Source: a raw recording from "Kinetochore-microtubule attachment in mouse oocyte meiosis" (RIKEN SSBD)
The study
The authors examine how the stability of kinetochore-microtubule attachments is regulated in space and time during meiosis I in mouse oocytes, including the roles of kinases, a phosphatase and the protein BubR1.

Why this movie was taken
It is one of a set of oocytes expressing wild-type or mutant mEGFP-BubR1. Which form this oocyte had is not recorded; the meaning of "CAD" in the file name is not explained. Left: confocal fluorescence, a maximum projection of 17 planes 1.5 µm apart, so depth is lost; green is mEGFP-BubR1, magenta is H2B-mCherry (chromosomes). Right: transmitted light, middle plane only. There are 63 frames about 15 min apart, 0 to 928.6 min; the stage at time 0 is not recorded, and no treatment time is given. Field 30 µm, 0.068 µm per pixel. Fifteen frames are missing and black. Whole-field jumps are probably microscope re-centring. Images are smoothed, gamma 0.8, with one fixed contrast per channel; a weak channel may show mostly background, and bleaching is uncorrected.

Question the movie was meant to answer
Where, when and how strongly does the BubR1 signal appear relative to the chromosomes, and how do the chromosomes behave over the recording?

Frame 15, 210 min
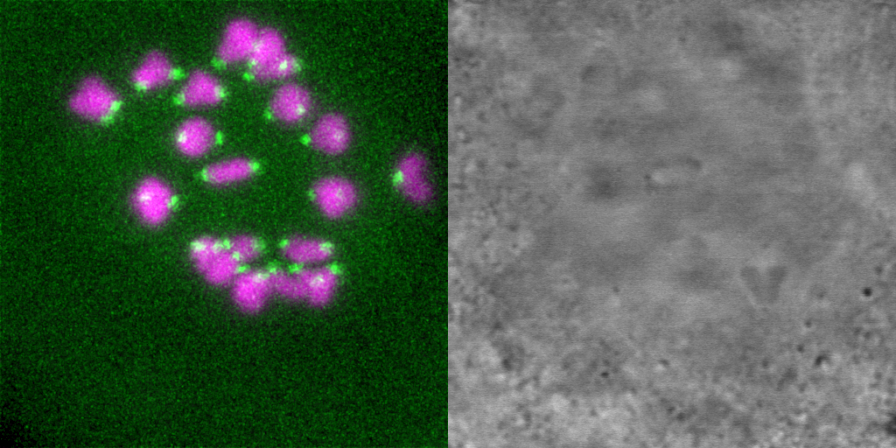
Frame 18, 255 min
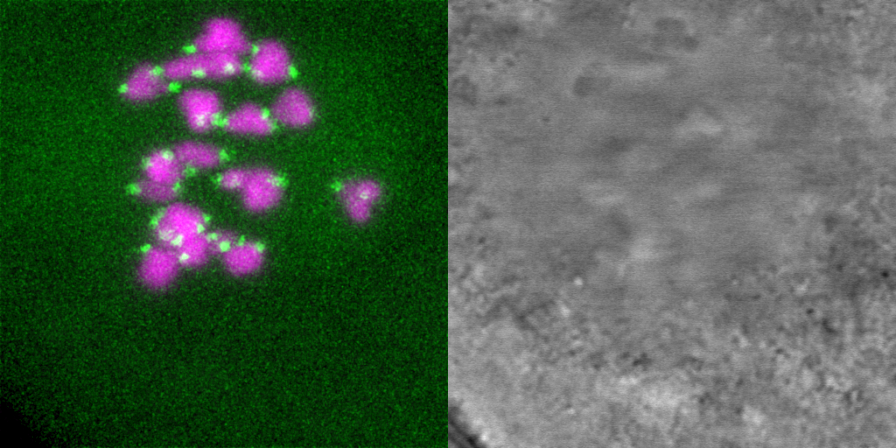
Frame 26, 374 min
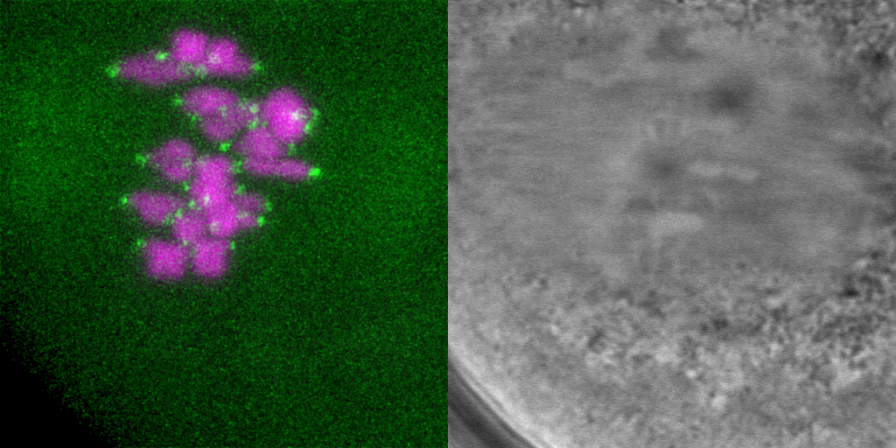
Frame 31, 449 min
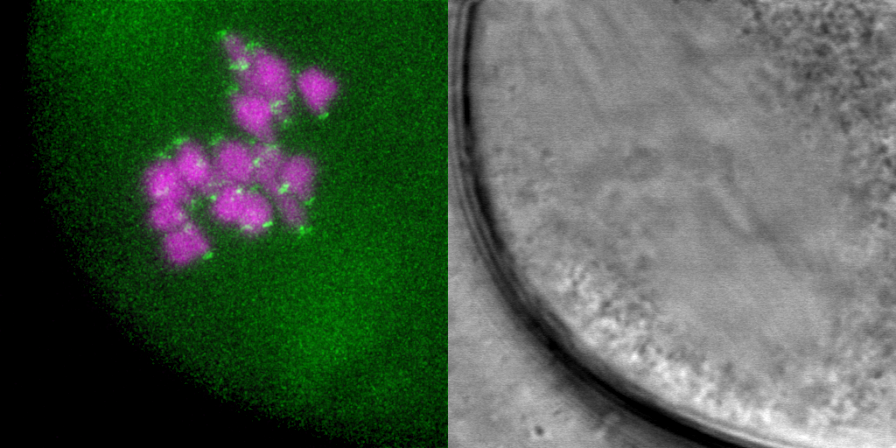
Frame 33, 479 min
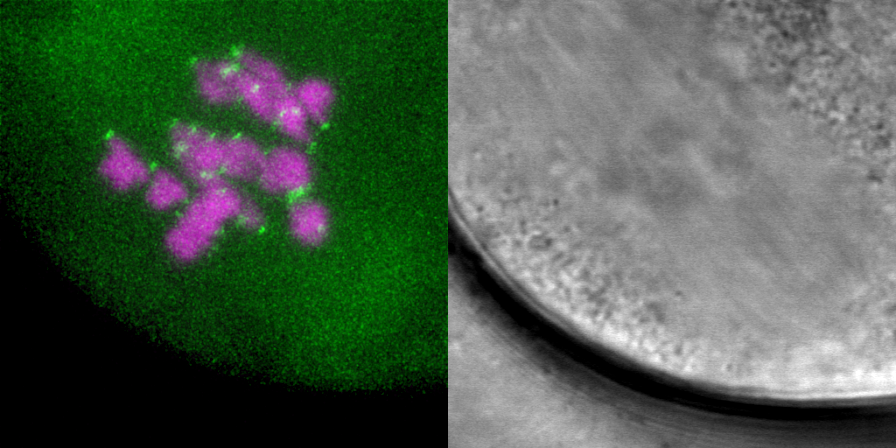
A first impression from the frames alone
Stretched, off-centre bivalents stay displaced for about 2 h with BubR1 brighter on the poleward outer kinetochore. Seen: a slender bivalent at one end of the belt protrudes toward one pole from 285 to 419 min, and another toward the opposite pole is clear at 315, 374 and 419 min. Both look strongly stretched, and the outer tip usually carries the brightest focus while the inner tip is dimmer or hidden. Inference: pull across a bivalent acts on both ends, so unequal BubR1 on one stretched bivalent would point to a cue local to each kinetochore, such as distance to the pole, fibre occupancy or Aurora A near the pole, rather than tension alone. It also suggests unbalanced forces that stay in a stalemate instead of recentring. Identity between frames is inferred, and crowding or chromatin overlap may dim the inner focus.

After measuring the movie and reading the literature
Stretched chromosome pairs protrude; tip brightness is one-cell only
Two stretched chromosome pairs stick out toward opposite sides in one mouse egg cell and their outer ends are among its brighter BubR1 spots, but only one pair is clearly brighter outside than inside, part of that is the inner spot being spread out, and a second cell with the same protrusions shows roughly equal ends.

The decisive tests cannot be run: no z-stack, constitutive kinetochore marker, pole, fibre or Aurora signal, and no secure identity between frames.

In mouse oocyte meiosis I, paired homologues (bivalents) are pulled toward opposite poles and gather in a belt. The first reader saw two stretched bivalents protruding for about two hours, brighter for BubR1 on the outer kinetochore, and inferred a cue local to each kinetochore.

The protrusions are seen. The left one is present in 6 of 7 usable frames (tip 6.4-7.5 µm from the centroid), the right one clearly in 5 of 7 (5.8-8.4 µm); one is absent at frame 28, the other drawn in at 25. Tilting the axis by 15 degrees changes the numbers but not the protrusion. A stalemate is not distinguished from repeated excursions.

The brightness claim is weaker. At peak, the right bivalent is 1.7-fold at frame 22, 3.2 at 26, 4.2-5.9 at 28 and 2.1-2.3 at 29, then 0.95 and 0.6. With a wider aperture it is 1.2-1.6 in 4 of 5 frames and 2.9 at frame 28; the left is 0.98-1.30. Random pairs of foci differ at least as much in 23-79% of cases in those four frames, and in 5% at frame 28.

Evidence against my reading is real. In frames 20-29 the outermost focus on each side, chosen by position alone, falls in the top brightness quarter in 10 of 14 cases (11 with the wide aperture; 3.5 expected), and the outer end exceeds the inner in 10 of 11 wide measurements. These frames share the same bivalents and are not independent.

It does not carry over. L10 protrudes in the same way, but its wide ratios are 0.63-1.12 in six frames, and outermost foci are in the top quarter in 2 of 18 cases (wide) or 8 of 18 (peak); L17 and L23 are near chance. The all-foci correlation averages +0.13, +0.11, -0.07 and -0.14 in L13, L10, L17 and L23.

The maximum projection with 1.5 µm planes could have produced much of the brightness difference, through crowding, depth and sisters overlapping at a tip but separating inside. It hides motion in depth too, though it would not create protruding chromatin. Excerpting to missing frames hides continuity.

The nearest paper opened, PMC12056248, supports pole-linked Aurora A regulation in oocytes, but nothing here tests it. The source abstract already makes PP2A recruitment independent of stretching. What remains is a possible inequality on one bivalent in 1 of 4 oocytes, clear in one frame.

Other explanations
1. Real inequality on bivalent B (unequal homologous centromeres or fibre occupancy), about 20%. For: outer brighter in 5 of 5 wide measurements, 2.9 at f28. Against: peak ratio 0.95 and 0.6 at f30-31; within the random-pair range in 4 of 5 frames. Strain unknown, no marker.
2. Position cue such as pole-linked Aurora A, about 10%. For: bright outermost foci on both sides in L13; weak positive correlation late in L13 and in 17 of 22 L10 frames. Against: L10 pair ratios 0.63-1.12 and wide outermost foci at chance (2 of 18 in the top quarter); mean partial rho -0.07 in L17 and -0.14 in L23, though those have weak kinetochore signal. Poles and Aurora not imaged.
3. Optical loss at inner, deeper or chromatin-covered foci, about 10%. For: it would brighten exposed tips on both sides. Against: brightness correlates only weakly with chromatin overlap in a check (rho -0.39 to +0.16; one frame, f29, nominally significant). Background green is not lower under chromatin (49-58 versus 42-56), but that does not test dimming of foci.
4. Lasting mechanical stalemate: cannot be told from repeated excursions or exchange of bivalents (A absent in f28, B drawn in at f25).

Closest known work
Nearest paper opened: PMC12056248 (passages): in mouse oocytes AURKA phosphorylates HEC1-Ser69 and matters for alignment, MTOC-targeted AURKA can do so, and it cites pole-proximal phosphorylation in early prometaphase I. Same: position-linked kinetochore regulation in meiosis I. Different: no BubR1 comparison between two ends seen.
- PMC4519087 (Chmatal 2015; not open): destabilisation at spindle poles in meiosis I; probably the closest, not read.
- Source abstract (record; paper not opened): same system; PP2A recruitment independent of stretch.
- PMC6063951 (opened in passages): hybrid mouse bivalents with unequal centromeres and kinetochores; BubR1 not seen.
- PMC12457643 (opened in passages): chromosomes stretch differently in inner and outer parts of the equator; misaligned chromosomes in Kif11 mutants; a different axis.
- PMC7363986 (opened in passages), PMC5347135, PMC8003821: related background; no end-to-end BubR1 comparison seen.
Left as possibly new: only unequal BubR1 on the two ends of one stretched bivalent, weakly supported here.

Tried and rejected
- All-foci correlation with distance from the equator: no consistent effect across four movies.
- Outermost-focus test by position: positive in L13, at or near chance elsewhere with the wide aperture.
- Line-profile windows for L10 gave 0.43-0.93 in f28-34 and 5.3 in f27, but depend on where the inner window falls; circular apertures gave 0.63-1.12 wide and 0.81-1.47 peak. I rely on the latter, so L10 tips are roughly equal, not reliably dimmer.
- Saturation as cause: too few pixels.
- L17 and L23 as paired controls: signal too weak and mixed with spindle fluorescence.
- Fate at anaphase: identity lost as the array turns from f31.
- Genotype comparison: not recorded.

